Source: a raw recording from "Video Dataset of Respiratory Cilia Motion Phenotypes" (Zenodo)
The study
The authors filmed mouse trachea samples under different temperatures, drugs and ACE2 manipulations, to build a benchmark collection for computer-vision methods that measure ciliary motion. The full set has 872 videos with masks of the ciliary area and beat-frequency values; neither is available here.

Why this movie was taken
It is one of several fields recorded as untreated controls, not chosen for an event. It shows a live tracheal explant from a BALB/c mouse (6-10 weeks), in L-15 medium with 10% serum at 22 C, imaged within 2 days of collection with the ciliated edge seen from the side. Grey is label-free transmitted light (DIC), one focal plane; there is no fluorescent marker. The field is 64 µm wide (0.0998 µm per pixel). There are 125 frames, 8 ms apart, from 0 to 0.992 s; each averages two raw frames taken at a stated 250 per second. No stimulus is recorded. The direction of the larynx is unknown. The recording is dim, so contrast stretching amplifies noise; small motionless dark specks are probably dust, and faint lines camera pattern. Frames are not registered.

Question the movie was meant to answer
What motion, if any, is visible along the ciliated edge and in the medium during this second, where is it, and does it repeat at a measurable rate?

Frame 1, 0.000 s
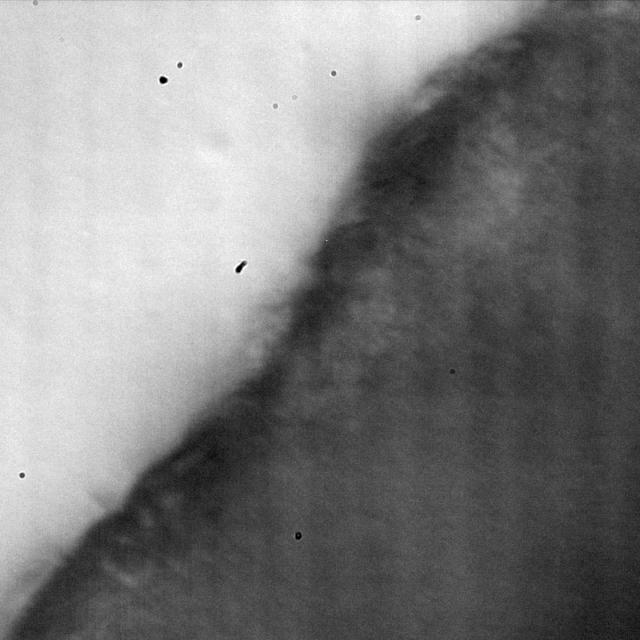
This is the ciliated lining of a mouse trachea seen from the side, with the epithelium as a dense, dark band and the medium-filled luminal space beyond it. In mouse trachea, multiciliated cells carry hundreds of motile cilia several micrometres long, interspersed with secretory cells. In each cilium, ATP-driven dynein arms slide neighbouring microtubule doublets, and the axoneme converts this into bending: a fast effective stroke, then a recovery stroke closer to the surface. Coordinated beating moves fluid and mucus toward the larynx. Cooling slows dynein, so at 22 C I would expect beating below its body-temperature rate, perhaps several to about 15 per second. Frames 8 ms apart should resolve that, and this untreated explant tests whether and where it occurs.

For now, the epithelium keeps a continuous but bulging luminal border, probably the rounded apices of cells or small cell groups. Faint, hair-like fringes project a few micrometres from the recess midway along the edge and from the lower border, and are probably ciliary tufts; other stretches look smooth or merely blurred. Those could lack cilia, or hold cilia out of focus or blurred by motion during the averaged exposure. One frame cannot show whether any cilium is beating.

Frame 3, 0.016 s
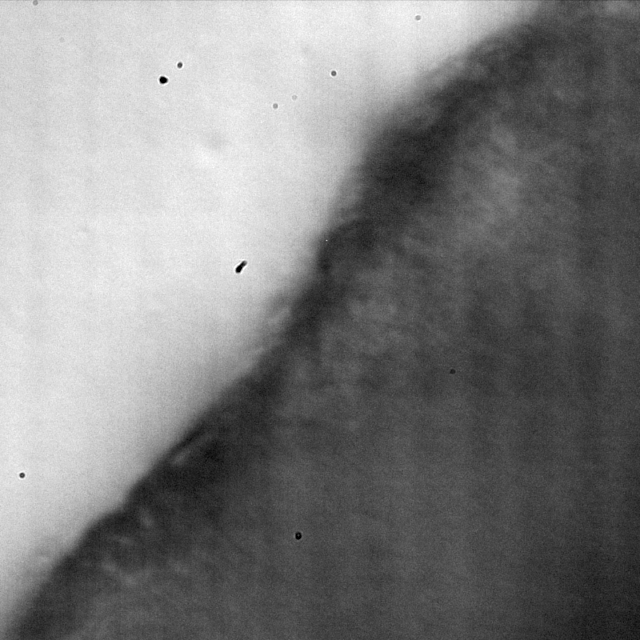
Cilia on this explant are moving: within 16 ms, projections at several sites change shape while the rounded cell contours and texture beneath them stay nearly fixed, so tissue drift cannot explain it. In the midway recess, the fringe resolves at 8 ms into separate strands reaching outward, then by 16 ms it lies closer to the surface. The fine tuft on the lower border has already disappeared from profile by 8 ms. Dynein-driven bending is the likely cause, because passive swaying would hardly reshape neighbouring tufts so differently and so fast.

The upper shoulder, which looked merely blurred, also changes: a pale gap above the cells fills in and its outline softens, so cilia probably beat there too, slightly out of focus. These differences in timing suggest that the sites are at different beat phases, but no cycle has repeated, so neither the rate, the effective-stroke direction nor a travelling wave can be determined. The medium shows no clear flow.

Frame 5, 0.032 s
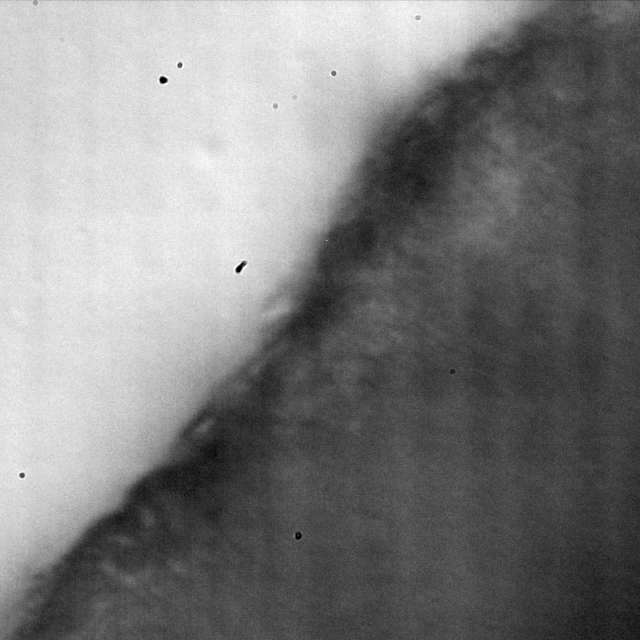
Cilia are also bending along the slope between the recess and the lower bulge, so the active zone extends beyond the obvious tufts. There, a paired dark and pale streak lying almost flat on the cells shifts about 2-3 µm toward the recess, mostly in the last 8 ms, leaving a dip in the outline where it had lain. Part of the seemingly smooth luminal border was therefore a layer of low-lying cilia, not bare cell apices.

The streak could be one bundle sweeping along the surface, or neighbouring cilia bending in succession. Three frames cannot separate these, so neither a metachronal wave nor a stroke direction is established.

In the recess, strands stand clear of the surface again by 32 ms, and fine projections reappear on the lowest border. These resemble reversals within a beat, but different cilia may be entering profile, so I would not calculate a rate yet. A faint, defocused smudge in the medium has shifted less than 1 µm toward the lower border, too little to establish flow.

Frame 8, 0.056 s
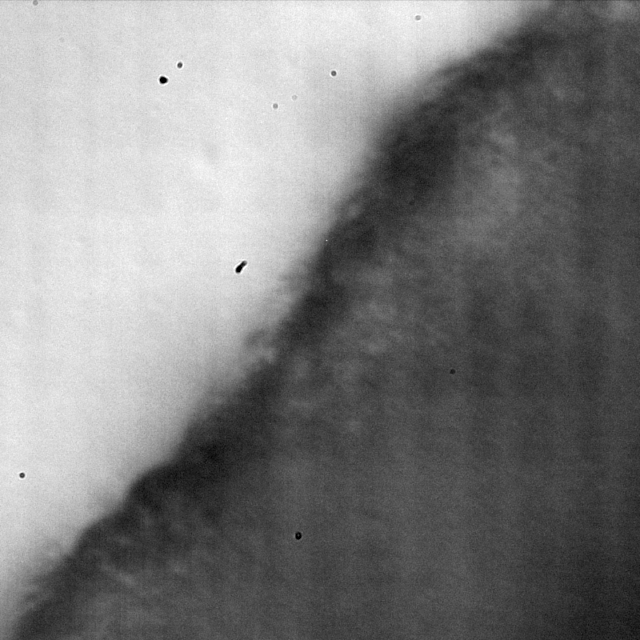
Cilia in the recess are bending one neighbourhood after another rather than as a single tuft. The strands that stood clear at 0.032 s tilt about 2 µm toward the upper shoulder by 40 ms, then lose definition. A second tuft rises a few micrometres down the slope by 48 ms and is curved at 56 ms, where the layer had lain nearly flat. This weakens the reversal I suggested earlier: the strands reappearing at 32 ms were probably different cilia, since a full cycle in about 24 ms would mean roughly 40 Hz, implausibly fast at 22 C.

The paired streak on the lower slope is gone within 8 ms, leaving a soft fringe, so those cilia probably lifted or left focus. A similar pale gap opens above the rounded cell below the shoulder by 56 ms, which suggests cilia are active there too.

Staggered timing fits metachronal coordination, but a travelling wave remains unproven, and no site has clearly completed a cycle. The smudge in the medium has now drifted about 1.5 µm toward the lower border since the start, a first hint of flow, though one object cannot establish it.

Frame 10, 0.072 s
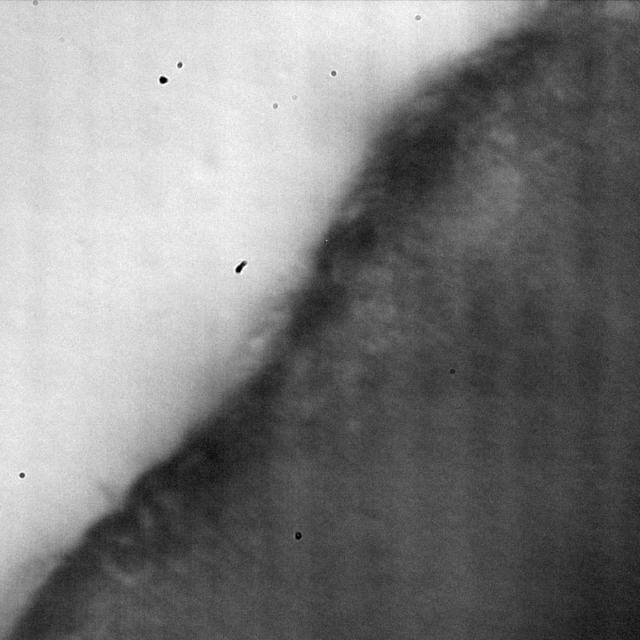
The notch between the lower bulges gives the first sign of a completed beat. A fine ciliary bundle becomes distinct there by 64 ms and stands about 4 µm into the medium at 72 ms, in the same place as the tuft that was present at 0.000 s and gone 8 ms later. If these are the same cilia, one dynein-driven cycle took about 72 ms, or 14 Hz, but a single interval cannot prove a rhythm.

Activity is staggered elsewhere. The recess tuft curved at 0.056 s loses its distinct outline by 64 ms, and at 72 ms its strands slant toward the upper shoulder, as the neighbouring strands did around 40 ms. That repeated lean suggests a shared stroke direction, but not whether it is effective or recovery. The lowest fringe remains until 64 ms, then gives way to a smoother outline, probably because its cilia flattened or left focus. Above the rounded cell, the pale gap narrows beneath a finely striated layer, which strengthens the case for cilia there.

The smudge in the medium continues toward the lower border, now a little over 2 µm from where it began. That is near 30 µm/s, compatible with ciliary pumping or bulk drift.

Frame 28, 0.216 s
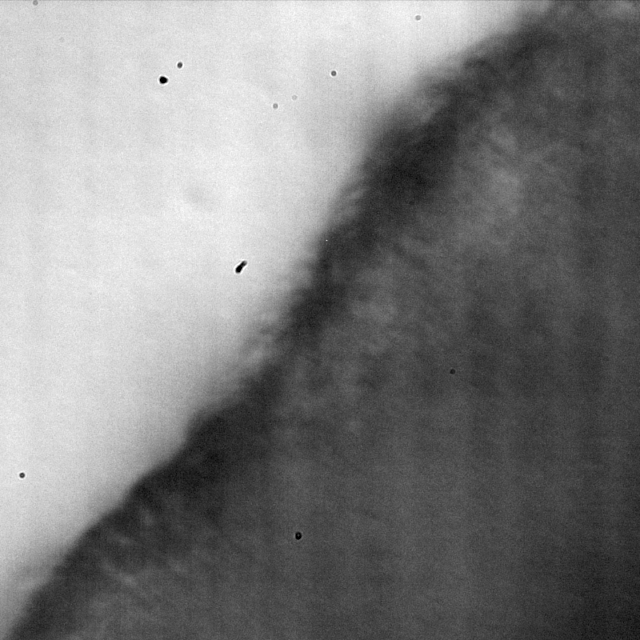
The cilia are beating repetitively, and a rate can now be estimated. The notch bundle seen at 0.072 s stands out again at 0.144 s, matching the interval since its first appearance at 0.000 s. The flat paired streak on the lower slope, last seen at 0.032 s, returns at about 0.088-0.112 s and again at 0.160-0.184 s, so it recurs every 70-80 ms. Both fit roughly 12-14 Hz, plausible for dynein at 22 C. This is still provisional, because no clear notch bundle is visible at 0.216 s, when another beat would be due.

Pale strands now resolve along the upper shoulder, supporting active cilia there. The rounded cell below it loses its sharp outline, probably because cilia cross in front of it. Peaks of activity remain staggered between sites, so metachronal coordination is likely but unproven.

The out-of-focus smudge drifts about 4 µm further along the epithelium toward the lower border, still at 25-30 µm/s. Such steadiness suggests flow, but the drift of one object does not reveal its cause or the effective-stroke direction.

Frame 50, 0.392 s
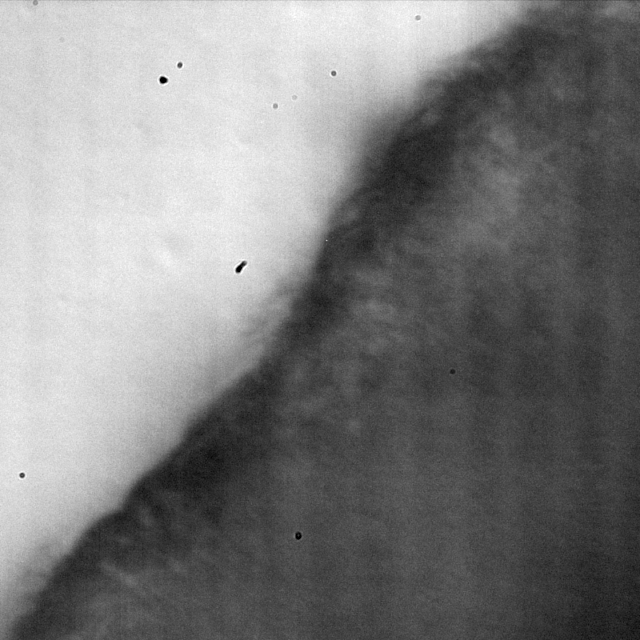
The cilia in the recess keep a steady rhythm: strands standing in profile at 0.320 s appear again at 0.384-0.392 s, after most of that fringe has sunk. The return after about 72 ms supports roughly 14 Hz there, with no sign that dynein-driven beating is failing in this untreated explant. The cilia above the rounded cell may be slower: their pale streak, bright at 0.208 s, is bright again at about 0.312 s, an interval nearer 10 Hz.

Within the recess cycle, the raised fringe shifts about 5-6 µm toward the upper shoulder in 24 ms, then flattens. Beside it, the rounded cell's outline is clear until about 0.352 s and blurs as a pale streak crosses it by 0.384 s, fitting cilia periodically overlying that cell.

Meanwhile the smudge in the medium drifts steadily the opposite way, about 5 µm in 176 ms (28 µm/s), strengthening the case for flow toward the lower border. The lean toward the shoulder may therefore be recovery, or a wave travelling against the flow (antiplectic). That is the traditional view of airway cilia, but in tracheae of six other species the waves ran with mucus transport instead [PMC8827335]. One defocused object cannot decide, and bulk drift of the medium remains possible.

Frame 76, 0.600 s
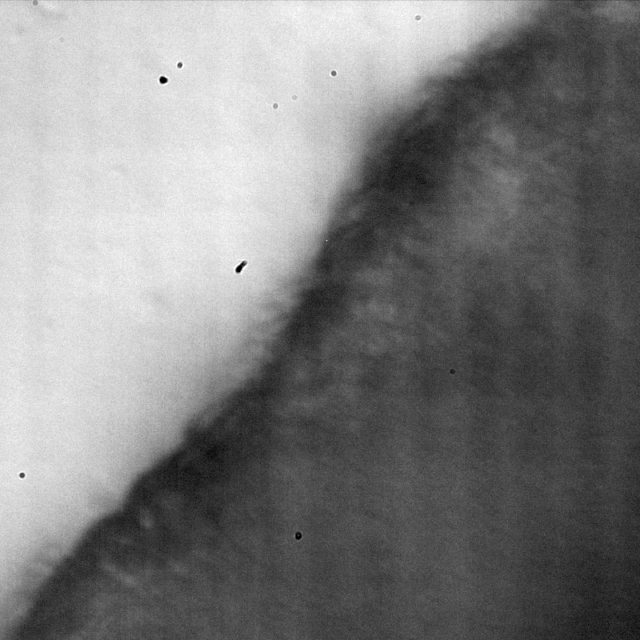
The cilia keep cycling with no visible change in vigour or active territory, but the edge does not share one tempo. The notch bundle projects at 0.528 s and again at 0.600 s, and the slope streak returns about every 72-80 ms, so both still run at about 13-14 Hz. On the shoulder, however, a similar pale streak seen near 0.456 s comes back only at about 0.560 s, roughly 10 Hz.

Within the last cycle, recess cilia lie low by 0.560 s, stand as sharp, separate strands at 0.576 s and have curved by 0.584 s. Meanwhile, pale strands on the shoulder shift about 6-7 µm away from the recess between 0.552 and 0.592 s, and the slope streak spreads toward the recess before vanishing. This shared direction fits metachronal waves heading toward and past the shoulder, though sweeping bundles could look similar. Different rates on slope and shoulder would make these separate local waves rather than a single one crossing the edge.

The smudge has advanced another 6 µm toward the lower border, still at about 28 µm/s. Opposite wave and flow directions would be antiplectic, but bulk drift remains possible.

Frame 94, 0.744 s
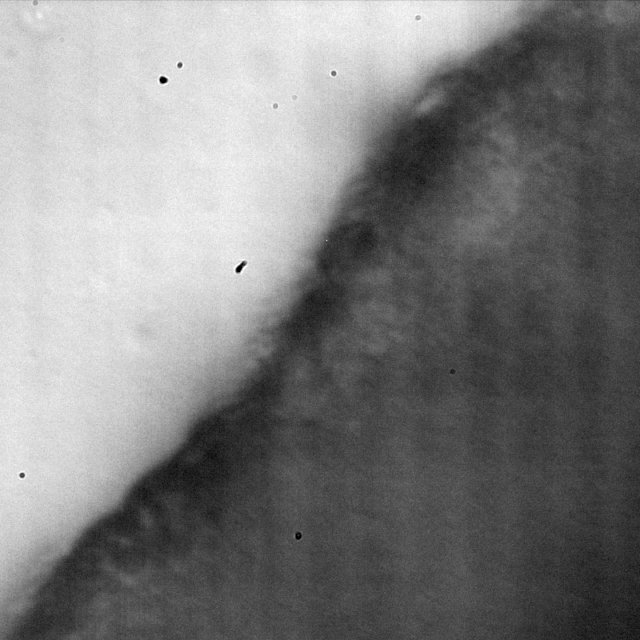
The cilia are still beating at every active site, and the slower tempo of the shoulder region is now clearer. A pale ciliary streak covers the rounded cell near 0.608 s and again at 0.712-0.720 s, about 104-112 ms later, or 9-10 Hz; the cell's outline is sharp in between, near 0.680 s, and again by 0.736-0.744 s as the cilia clear it. The shoulder streak seen at 0.648 s is back at 0.744 s, about 96 ms later. On the lower slope, by contrast, the streak returns from about 0.632 to 0.704 s, a cycle near 72 ms (13-14 Hz). Two such cycles after 0.600 s the notch bundle is not evident, so its cilia probably vary slightly in period or move out of focus.

The streak over the rounded cell fades by 0.728 s, and a pale streak brightens on the shoulder about 14 µm away by 0.736 s. That order fits a wave heading past the shoulder, but the jump could equally join separate wavefronts.

The smudge in the medium moves about 3.5-4 µm toward the lower border (near 25 µm/s). A second, fainter one farther from the epithelium keeps pace within error, so neither ciliary flow nor bulk drift is excluded.

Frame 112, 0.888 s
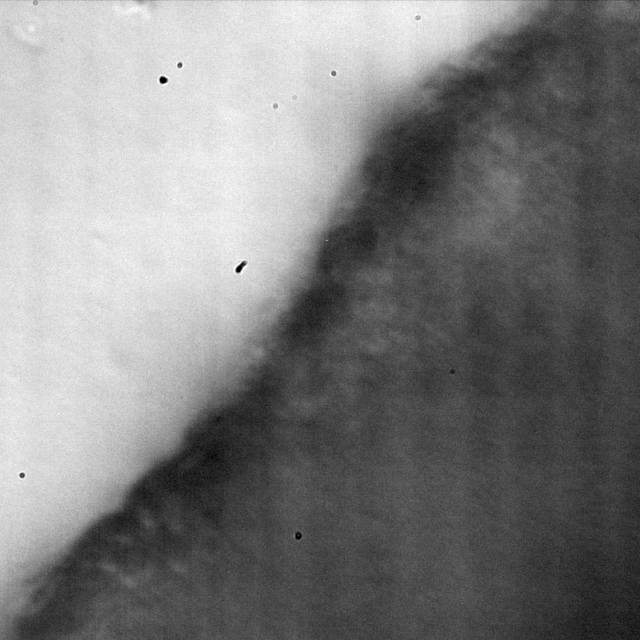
The cilia are still beating strongly after nearly a second, each region at its own pace. The shoulder streak seen at 0.744 s is back in almost the same place at 0.840 s, about 96 ms later, repeating its previous interval and fitting about 10 Hz. Over the same stretch the lower-slope streak returns from about 0.784 s to 0.856 s, nearer 13-14 Hz. Neighbouring groups of cells therefore seem to hold different rates, rather than one rate varying from beat to beat.

Two ciliary streaks then advance together: the shoulder's moves about 5-6 µm away from the recess by 0.864 s, while the slope's moves a similar distance into the recess by 0.864-0.872 s and fades by 0.880 s. This shared direction strengthens the metachronal reading, though sweeping bundles could still contribute.

In the medium, the smudge drifts on toward the lower border at about 25 µm/s. An object some 34 µm from the epithelium moves the same way at only about 14 µm/s. A current arriving from elsewhere in the chamber should slow, not quicken, beside the tissue, so this gradient favours cilia-driven flow over uniform bulk drift, although the objects' depths are unknown.

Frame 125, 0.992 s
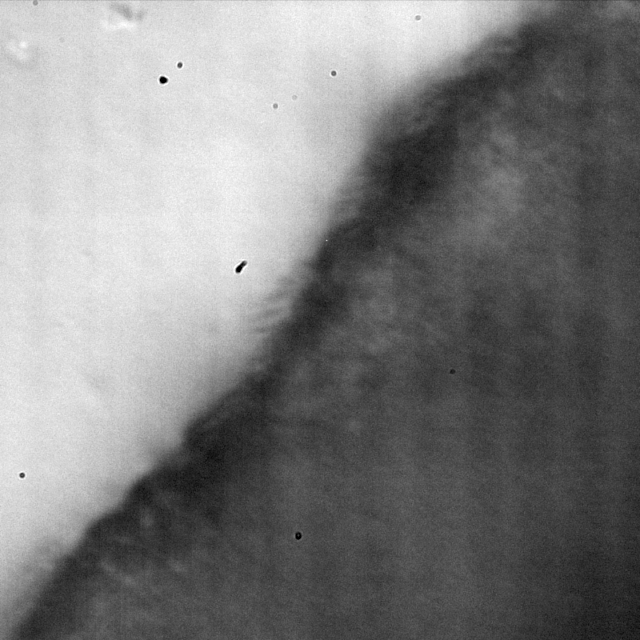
The cilia complete another cycle as the recording ends, each region at much the same pace as before. Recess strands stand in profile around 0.920-0.936 s, lose definition, and stand out sharply again by 0.984-0.992 s. The slope streak reaches the recess by 0.944 s, roughly 72-80 ms after its last arrival, and has gone by 0.960 s. These fit 13-14 Hz. The streak above the rounded cell peaks near 0.944 s, 224 ms after it covered that cell at 0.720 s, which fits two cycles of about 112 ms (9 Hz). The shoulder streak is bright at 0.952-0.960 s, a similar interval after 0.840-0.848 s. So the shoulder region stays slower, with no sign of dynein-driven beating failing anywhere.

The shoulder streak then broadens into a fringe without clearly advancing, so a metachronal wave is still likely rather than proven by these frames.

In the medium, the smudge near the epithelium drifts about 3-3.5 µm toward the lower border, while the object some 34 µm away covers only about 1.4 µm. The speed gradient therefore persists and supports flow driven at the ciliated surface, but depth differences could contribute, and the effective-stroke direction stays unresolved.

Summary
Multiciliated cells on this tracheal edge beat throughout the second, probably as dynein arms converted ATP energy into axonemal bending. By 0.016 s cilia were already changing posture above nearly fixed cell bodies. By 0.032 s the active zone included low-lying cilia on the lower slope. The notch bundle of 0.000 s returned at 0.072 and 0.144 s, and recess cilia stood up, leaned toward the upper shoulder and sank repeatedly, with strands in profile near 0.320, 0.392, 0.576, 0.920-0.936 and 0.992 s. Beat phase fell progressively later toward the shoulder over about 30 µm of slope and recess, and again along the shoulder, farther than one cilium should reach. This supports local metachronal waves moving at roughly 100-200 µm/s. Around the rounded cell between them the order reversed, so no single wave crossed the edge.

Beating did not fail. Meanwhile, a defocused smudge about 9-13 µm from the epithelium travelled roughly 27 µm toward the lower border at a nearly steady 27 µm/s, already under way in the first tenth of a second. Other objects moved the same way, at about 24 µm/s some 20 µm out and 14 µm/s some 34 µm out. Faster motion near the surface favours ciliary pumping, but object depths are unknown and bulk drift may contribute.

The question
The movie answers the motion question clearly, the rate by region, and the cause of flow only indirectly. Cilia beat in the recess, notch, lower slope and upper shoulder, above the rounded cell, and along the lowest border. Recess and notch recurrences (0.072, 0.144, 0.528, 0.600 s; 0.320, 0.392 s) fit about 13-14 Hz, as does the upper slope; the foot of the slope runs near 12 Hz. Shoulder streaks near 0.65, 0.74, 0.84 and 0.95 s fit about 10 Hz, and those above the rounded cell (0.608, 0.720, 0.944 s) about 9 Hz. No single cilium was followed through a cycle. The medium moves toward the lower border (smudge at 0.000, 0.216, 0.744, 0.992 s), but neither the larynx direction nor the effective stroke is known.

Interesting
1. Cilia on the shoulder and above the rounded cell beat more slowly (9-10 Hz) than recess and notch cilia (13-14 Hz), with a sharp change within a few micrometres beside the rounded cell. Cells could differ in dynein activity, maturity or mechanical load. Confidence is fairly high, because both halves of the second show it, though it is one field. Longer recordings of several fields would test whether such frequency domains are stable.

2. Ciliary phase travels toward the shoulder on the slope, in the recess and along the shoulder, opposite to drift in the medium. This could be an antiplectic wave or recovery-stroke sweeping. Tracheae of six other species showed waves running with transport instead [PMC8827335], so the direction here matters. Confidence is moderate for the wave and low for its relation to the stroke. Phase maps with tracer beads, before and after reversibly stopping the cilia, would separate wave, stroke and bulk drift.

3. A rounded body about 5-6 µm wide below the shoulder is periodically hidden by cilia (clear at 0.744 s, obscured at 0.216 s), and it lies where the two beat rates meet. It could be a bulging secretory cell or a cell being shed; its identity is a guess. Live labelling of secretory cells and cilia, with focal stacks, would identify it.

